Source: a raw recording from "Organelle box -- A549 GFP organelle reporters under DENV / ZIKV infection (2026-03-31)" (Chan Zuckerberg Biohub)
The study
Live A549 human lung adenocarcinoma cells, each well carrying one GFP-tagged organelle marker, were imaged in 3D every 6 hours on a spinning-disk confocal, in two uninfected wells, one Dengue-infected well and one Zika-infected well.

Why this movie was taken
It is one field of an uninfected control well (B6), one of 17 uninfected fields with this marker; 9 Dengue and 9 Zika fields share its layout and fixed contrast. The collection allows organelles to be compared with and without infection. It was not chosen for what it shows and may be uneventful. Left: GFP-tagged RAB11A, a marker for recycling endosomes, as a maximum projection that may not span the whole cell depth; gamma 0.7, and the brightest parts can saturate. Right: label-free phase of the same field, one plane, reconstructed from brightfield. Four frames, at 0, 6, 12 and 18 h after the first; 0.352 µm per pixel. Cells can move, divide or detach unseen between frames. There is no correction for bleaching, drift or focus. Machine-predicted nucleus and membrane channels are not shown.

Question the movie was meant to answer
Without virus, how do the RAB11A signal, cell shape and cell coverage compare across the four time points?

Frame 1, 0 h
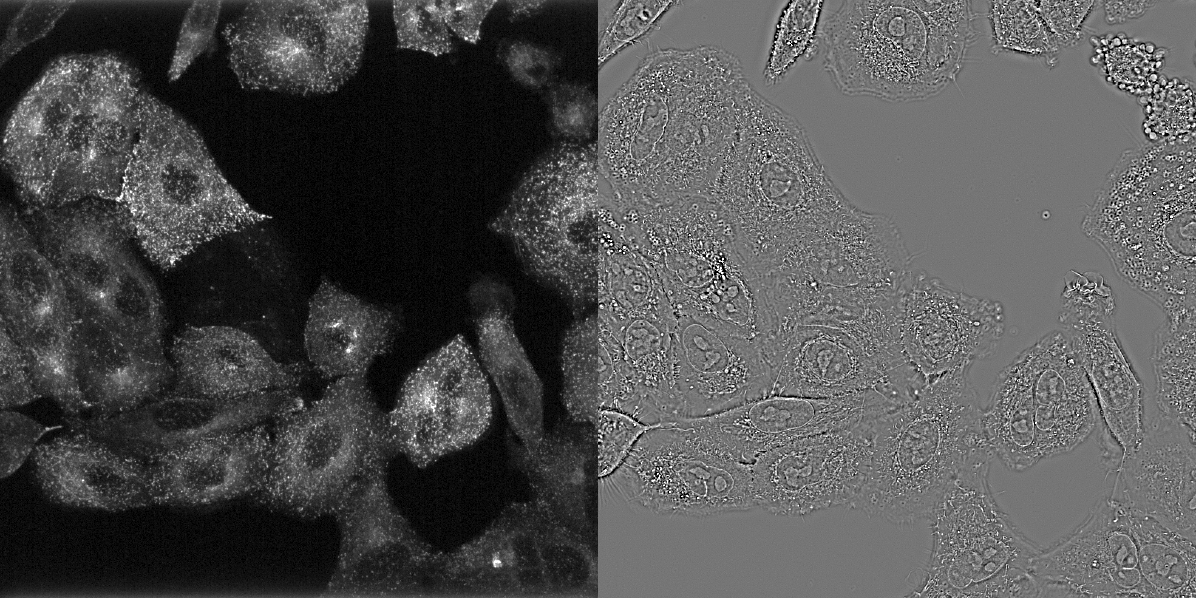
These A549 cells, a lung epithelial tumour line, are growing as a spread, subconfluent sheet over roughly 70% of the field, and their GFP-RAB11A marks the recycling pathway. RAB11A is a small GTPase that, from work in many cells, cycles onto recycling endosomes in its GTP-bound form and recruits effectors and motors. These carry internalised receptors and adhesion proteins along microtubules, often via a compartment near the centrosome, back to the plasma membrane. This uninfected well provides the baseline for asking whether dengue or Zika virus disturbs that traffic.

At the start, most cells hold RAB11A as many fine puncta through the cytoplasm, sparser over the nuclei. Several also gather it into bright juxtanuclear clusters, probably the pericentrosomal recycling compartment, while a few concentrate it at pointed edges and along a cell–cell border, where cargo may be delivered. Expression differs widely: one flat cell obvious in phase is almost dark beside bright neighbours, so brightness largely reflects how much marker each cell carries, not its recycling rate.

Phase shows flattened cells with intact nuclei and nucleoli, bordering a large cell-free area they could spread into. Two rounded, heavily blebbed cells touch each other at its edge, with hazy RAB11A signal that may partly reflect their height. They could be dying, or be sisters that have just divided and not yet respread; one frame cannot tell.

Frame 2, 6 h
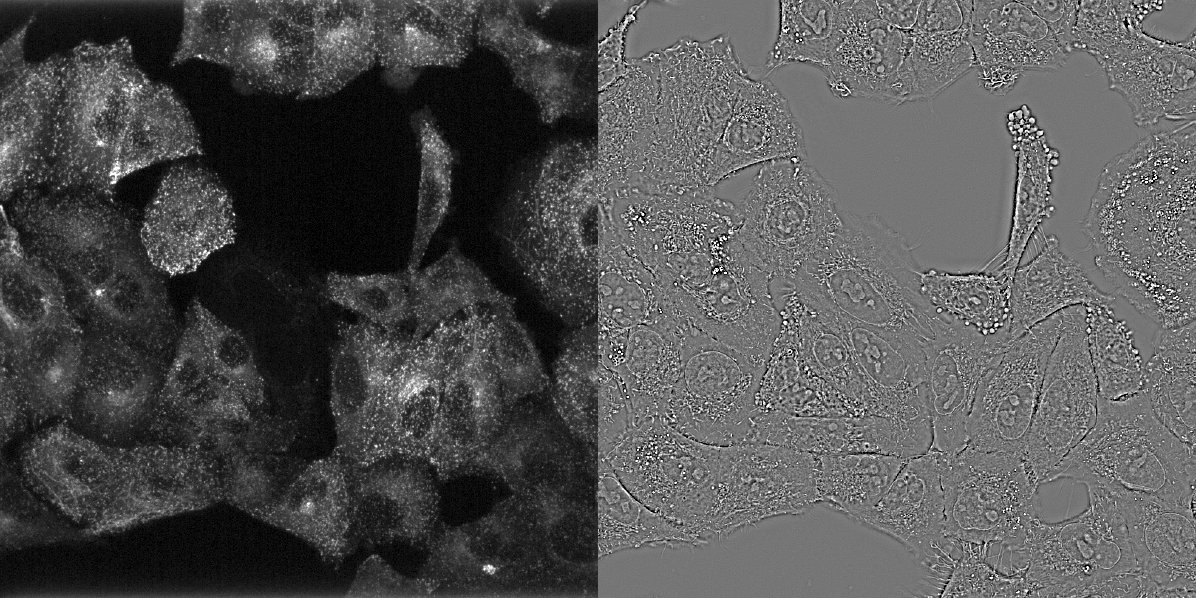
The uninfected sheet grows and fills in its open ground, now covering roughly 80% of the field, while RAB11A keeps its basic organisation. Cells now occupy more of the upper edge, and those at lower right have closed up, shrinking the gap among them about sixfold to a small pocket. Migration and spreading could explain this, probably helped by unseen divisions.

The bright cell that had pointed edges is now compact, and a real cell-free slit in phase parts it from the neighbour above. Its area fell from about 1,600 to 900 µm² and its total marker by over 40%, at similar mean brightness. Retraction alone should not lose marker, so the cell may have divided, with a sister across the slit whose nucleus looks alike; no division was captured. Its puncta remain dense out to the rim. Phase also shows two large nuclei in the nearly dark area where one was clear before, so it holds two low-expressing cells or one binucleate cell.

The two rounded blebbed cells are no longer recognisable and flat cells lie nearby; they may have detached, moved or respread. Other cells now bleb: a spindle-shaped one projecting into the gap, a small one touching its base and another to its right. All retain punctate RAB11A and the small ones have nuclei, so blebbing alone does not establish death; respreading after division is one possibility.

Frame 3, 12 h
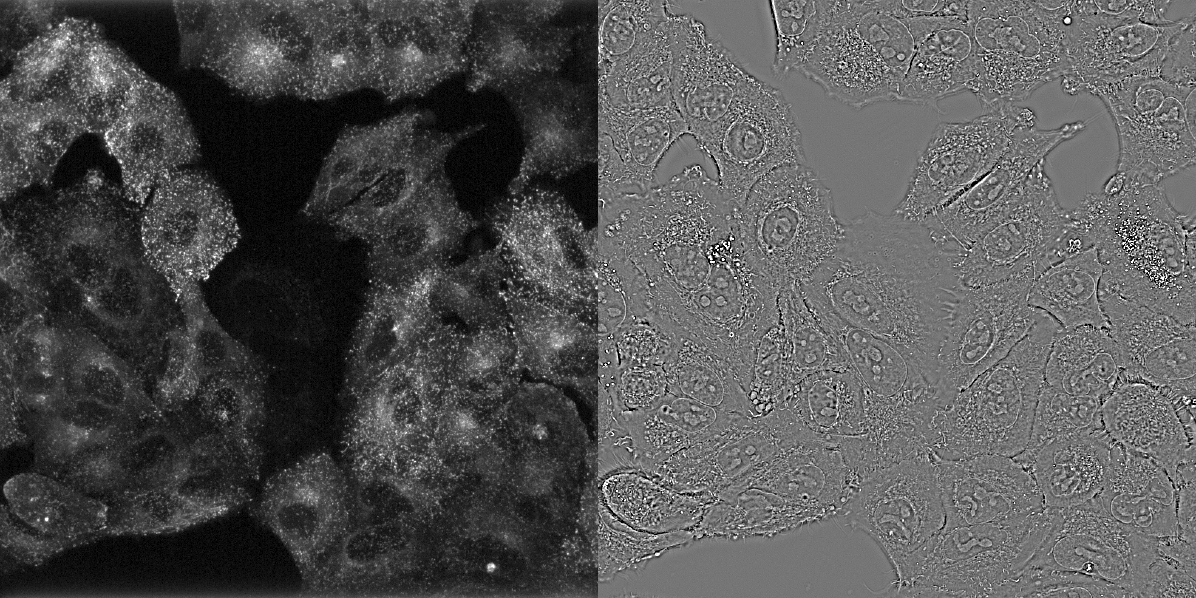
The uninfected cells keep spreading into open ground and packing together, covering close to 90% of the field, with RAB11A organisation intact. Where the blebbed spindle cell projected, flat cells now spread into the gap, two of them flanking a narrow cleft. Similar, moderate RAB11A brightness would suit daughters of that cell, but neighbours moving in could look the same, as no division was captured. These cells carry fine puncta and a few linear streaks, possibly recycling tubules or carriers aligned along the cytoskeleton.

The lower-right pocket has closed and the cleft beside the large right-hand cell has mostly filled. That cell, if the same one, now covers less area, so its denser puncta may reflect compaction rather than more RAB11A. Coverage is not one-way: an arched gap now lies among the upper-left cells, while the slit beside the bright cell has nearly closed; the gap may be that slit displaced. The nearly dark area has a broad, thin lamella in phase, so low marker does not mean empty substrate.

Juxtanuclear clusters persist in several cells. Two cells, at lower right and lower left, have rounded up with coarse contents and no clear nuclear outline, and most of their RAB11A is diffuse. The right-hand one gathers a bright central cluster. They are possibly entering mitosis, when recycling endosomes can associate with centrosomal proteins in other human cells [PMC8933627], but no chromosome marker confirms it.

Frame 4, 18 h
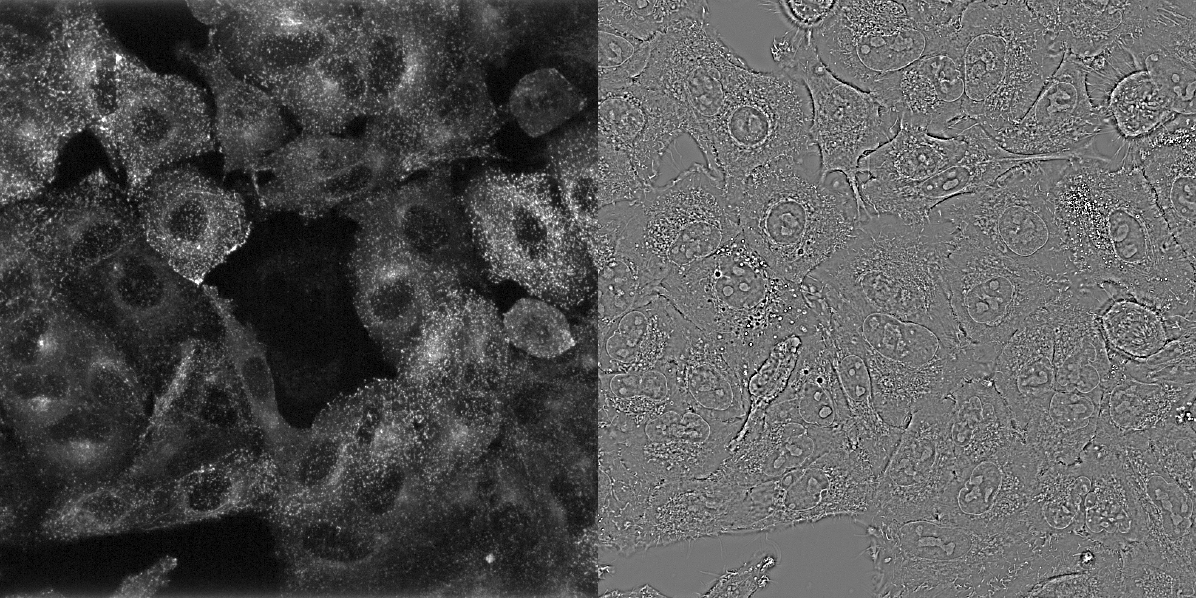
The uninfected cells have bridged most of the large upper gap and cover about 96% of the field. The upper cells now meet the pair that flanked the cleft, one cell spans toward the upper-left group, and thin RAB11A-positive processes trail from their edges, consistent with active migration. Closure remains incomplete: the arched gap persists, a corner of the upper gap remains, and the lower gap now holds a blebbed, elongated cell carrying puncta. Spreading is not the only source of cover, because nuclei and rounded cell bodies countable in phase have risen from about 32 at the start to about 48. Cells have therefore been added by division, by entry from outside the field, or both.

RAB11A stays punctate, with juxtanuclear clusters in several cells. Its mean signal over cell-covered area is within about 8% of the starting value, so the brighter field reflects more cells rather than more marker per area. The compact bright cell still carries more of it along its border toward the dark area, most sharply at an edge and tip, possibly as carriers delivering or retrieving cargo there. Two rounded cells on the right show more diffuse signal with fewer distinct puncta. They may be entering division or losing adhesion; no chromosomes or daughters settle which. Over 18 h, this baseline is one of rising cell number and coverage and changing shapes, with stable RAB11A organisation.

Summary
RAB11A is known from other work to cycle onto recycling endosomes, where it recruits effectors and motors that return receptors and adhesion proteins to the plasma membrane, often through a compartment near the centrosome. In A549 cells, depleting the RAB11 effector RCP slows migration and impairs N-cadherin return to the surface [PMC5739595], though these frames show where the marker sits, not cargo flux.

At 0 h these uninfected A549 cells border a large open area and carry RAB11A as cytoplasmic puncta, with juxtanuclear clusters in several cells. By 6 h the upper cells have advanced, the lower-right gap has shrunk to a pocket, and a bright cell has lost its pointed corners and over 40% of its total marker, beside a new slit. By 12 h that pocket has closed, flat cells have spread into the central gap, an arched gap lies among the upper-left cells, and two cells have rounded up. By 18 h cells have bridged most of the upper gap, while others are rounded or blebbed. Migration and spreading probably drive the filling, and added cells contribute: nuclei and rounded bodies countable by eye rise from about 32 to 48, through unseen division, entry or both. RAB11A remains punctate in most cells throughout.

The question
The movie largely answers this for one field. Cell coverage rises at every step, roughly 70, 80, 89 and 96%, although local gaps persist or open. Cell shapes change at every interval: blebbed cells are present at all four times, corners are lost by 6 h, rounded cells appear at 12 and 18 h, and flat cells pack together. RAB11A keeps its punctate and juxtanuclear pattern in all four frames, with large differences between cells. Its mean over cell-covered area varies by less than 8% and punctum density stays level, so the whole-field signal rises by about a quarter because more ground is covered. Bleaching, focus, thickness and changing cell mix could still hide a small change per cell. Two further uninfected fields also filled in without an obvious loss of signal per area, but three fields do not establish the control range or any infection effect.

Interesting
Blebbed cells recur: a touching rounded pair at 0 h, a spindle and smaller nucleated cells with RAB11A puncta at 6 h, one within the sheet at 12 h, and elongated cells at 18 h. They may be respreading after division, migrating or becoming stressed. I am confident of the shape, not the cause. Imaging every few minutes with chromatin and caspase reporters would separate these.

The bright cell concentrates RAB11A at corners and a border at 0 h and, if it or a daughter is the compact cell seen later, more along the side facing the dark area from 6 h, with a sharp edge and tip at 18 h. This may be local recycling of integrins or cadherins, with moderate confidence; membrane folding is an alternative. Its loss of area and total marker by 6 h, with a look-alike nucleus across the slit, suggests division. Tagged cargo, a membrane marker and acute RAB11A inhibition would test the first idea, and frequent imaging the second.

Dense phase granules occur in the dim upper-left cells and in the brighter right-hand cell at all four times, if these are the same cells, so granule load does not simply follow RAB11A signal. They could be lysosomes, lipid droplets or lamellar bodies; their identity is a guess. LysoTracker, lipid dyes and ABCA3 staining would discriminate.

